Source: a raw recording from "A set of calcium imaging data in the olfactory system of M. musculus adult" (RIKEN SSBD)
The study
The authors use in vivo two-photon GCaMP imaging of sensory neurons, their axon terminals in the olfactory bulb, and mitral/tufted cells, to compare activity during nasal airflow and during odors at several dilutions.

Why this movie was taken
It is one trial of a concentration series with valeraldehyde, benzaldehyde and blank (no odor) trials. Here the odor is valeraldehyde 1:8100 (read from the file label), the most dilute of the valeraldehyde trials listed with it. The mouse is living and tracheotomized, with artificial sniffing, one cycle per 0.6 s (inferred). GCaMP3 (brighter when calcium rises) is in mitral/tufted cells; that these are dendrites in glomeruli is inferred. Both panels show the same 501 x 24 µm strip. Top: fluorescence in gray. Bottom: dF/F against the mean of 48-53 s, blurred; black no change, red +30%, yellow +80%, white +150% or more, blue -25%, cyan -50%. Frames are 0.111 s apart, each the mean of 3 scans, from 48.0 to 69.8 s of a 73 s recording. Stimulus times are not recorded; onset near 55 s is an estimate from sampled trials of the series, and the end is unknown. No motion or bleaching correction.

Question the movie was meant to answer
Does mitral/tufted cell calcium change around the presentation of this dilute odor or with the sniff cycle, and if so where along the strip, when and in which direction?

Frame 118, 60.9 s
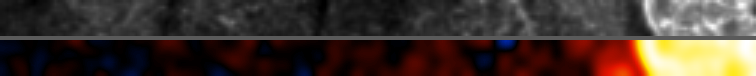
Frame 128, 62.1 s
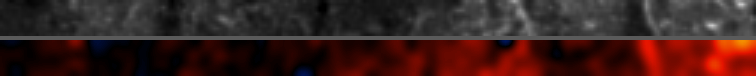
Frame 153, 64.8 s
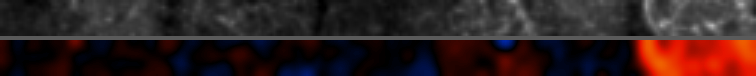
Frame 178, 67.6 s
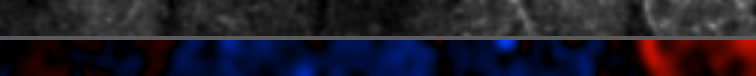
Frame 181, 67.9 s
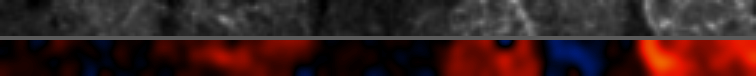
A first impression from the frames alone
The after-response dips and then rebuilds, which simple odor washout does not predict. Seen in frames and notes: calcium collapses after 61.3 s, the peak due near 61.9 s is missing, and the interior is very low at 62.3 s. Sniff-locked peaks then grow from about +28% to +37% over three sniffs and fade only after about 65 s. Monotonic clearance of residual valeraldehyde should give the largest after-response first. Inference: a transient pause (post-burst inhibition, receptor or synaptic adaptation, or slow hyperpolarization) may lie over a slowly clearing odor. Odor trapped in and re-released from mucus or tubing could give the same shape.

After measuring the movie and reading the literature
A skipped sniff before the odor after-response
In one trial, after a dilute odor ended, the strongly responding spot in this mouse's smell centre showed no response to one sniff, then answered the following sniffs again, slightly more strongly over the first three, before slowly fading; whether the nose and brain were recovering or the odor supply itself dipped and returned is not known.

What cannot be tested comes first: odor at the nostril was not recorded, sensory terminals were not imaged here, no drug was applied, and there is no second trial at 1:8100. The cause is therefore open.

What is seen, in one trial, is clear in part. When the most dilute valeraldehyde ended, the strongly responding glomerulus skipped a sniff. Its calcium fell as one exponential from 61.5 to 62.3 s, through the time a peak was due. Sniff-locked responses then returned, with raw peaks of 55, 63, 73 and 70%, and faded after about 65 s. Only about five frames cover each sniff, which distorts peaks. Measured over exact cycles, drive was 193, 1, 41, 46, 56, 48, 49. The return is thus mostly a jump back after one missing sniff, with a modest further rise (1.0-1.7% of simulated flat trials do as well, uncorrected). The exact zero depends on the assumed calcium decay, although the missing sniff is below the next three at every decay tried.

Tissue drift was negligible, all sub-regions agree, and two other glomeruli still followed the sniff; a third was too variable to judge.

Other trials limit the claim. A complete missing sniff with a rebuild occurs in 1 of 3 valeraldehyde trials. At 1:900 there is a partial one-sniff dip; at 1:100 the low point mostly continues a decline and is followed by a rise. After-responses occur in 3 of 3 valeraldehyde trials, stronger and longer at higher concentration, and in 0 of 2 blank and benzaldehyde trials. Lingering odor is the natural inference.

Two explanations are nearly level. The pathway may be desensitized by six seconds of odor and undershoot when odor drops to a residue (about 42%); the 1:100 trial, weaker late in odor than after it, suits this. Or the valve may flush clean air and odor seep back (about 40%); the shared timing and the quick return suit that. Bulbar inhibition is possible (13%), since another glomerulus stays nearly 30% below baseline for seconds after strong odor. Adaptation models fitted poorly and did not reproduce the missing sniff, which counts against the favoured reading.

The nearest paper opened, PMC13066794, describes persistent post-odor activity in mitral/tufted glomeruli; concentration-dependent adaptation of their input is also in print. Only this particular order of events was not found, and the source paper could not be read. It is a small, sound observation of a familiar kind.

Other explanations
1. Odor delivery dips and returns (clean-air flush at the valve, then re-release from tubing or mucus), about 40%, nearly level with the favoured reading. FOR: the low point falls within 1-2 sniffs (about 61.4-62.0 s) in all 3 valeraldehyde trials; odor clearly lingers; a return almost to plateau after one sniff suits a brief flush. AGAINST: does not explain why the 1:100 response is lower late in odor than after it. Odor was not measured.

2. Bulbar post-burst inhibition or slow hyperpolarization as main cause, about 13%. FOR: G4 sits 27-30% below baseline for seconds after benzaldehyde 1:900 and valeraldehyde 1:100. AGAINST: lasts seconds there, one sniff here; a different glomerulus.

3. Imaging, sampling or sniffing artefact, about 5%. A skipped inhalation is unlikely because G3 and G4 stay modulated; G2's small modulation (9%) is neutral because it also varies widely at other sniffs. Sampling phase explains part of the apparent growth but not the missing peak.

4. Monotonic washout with nothing else. Disfavoured: drive at the missing sniff is below the next three at every tau tried (28 or less, then 41 or more). Against the growth alone the evidence is weaker (P 0.003-0.02, one trial).

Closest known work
Nearest: PMC13066794 (opened, passages). M/T glomerular GCaMP in awake mice; responses after odor end are anticorrelated with on-responses and persist, tentatively attributed to release from inhibition and adaptation. Same: post-odor dynamics of M/T glomeruli. Differs: fixed concentrations, awake. Left as new: only the single-trial order of a missing sniff, a modest rebuild and a fade, in the same direction as the on-response; I did not see this in the passages read.

PMC8059884 (opened, passages): glutamate input to M/T dendrites shows adapting, facilitating and slowly returning responses, more adaptation at high concentration. No dip-and-rebuild in the passages read.

PMC6397952 (opened, passages): M/T cells that respond to concentration decrements between sniffs; spikes.

PMC4585128 (opened, passages): peripheral habituation after 30 s odor, recovery over minutes.

PMC3578271 (opened, passages): juxtaglomerular off cells. PMC5951802 and PMC5719977 (opened, passages): habituation and background odor.

PMC4672005 (abstract only): M/T adaptation and concentration dependence.

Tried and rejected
Deconvolution with tau 0.2-0.5 s: the missing peak holds, an exact zero does not. Frame-window drive replaced by exact-cycle drive, which shrank the rebuild and removed the alternation between sniffs. Sub-regions: no local origin. Registration: negligible in the main movie, up to 1.1 px in 1:100, so its sustained level may be slightly affected. Four clearance and adaptation models: poor fits. Lower-panel colours: same order, not converted to percent. The first registration attempt failed on a software argument.

Processing: each frame is the mean of 3 scans, the top panel is lightly smoothed, the display gamma was inverted approximately and any black-level offset is unknown. These change percentages and sampled peak heights but cannot remove one 0.6 s cycle. The excerpt ends at 69.8 s, so the end of the fade is not seen. The single optical plane does not show the whole glomerulus.

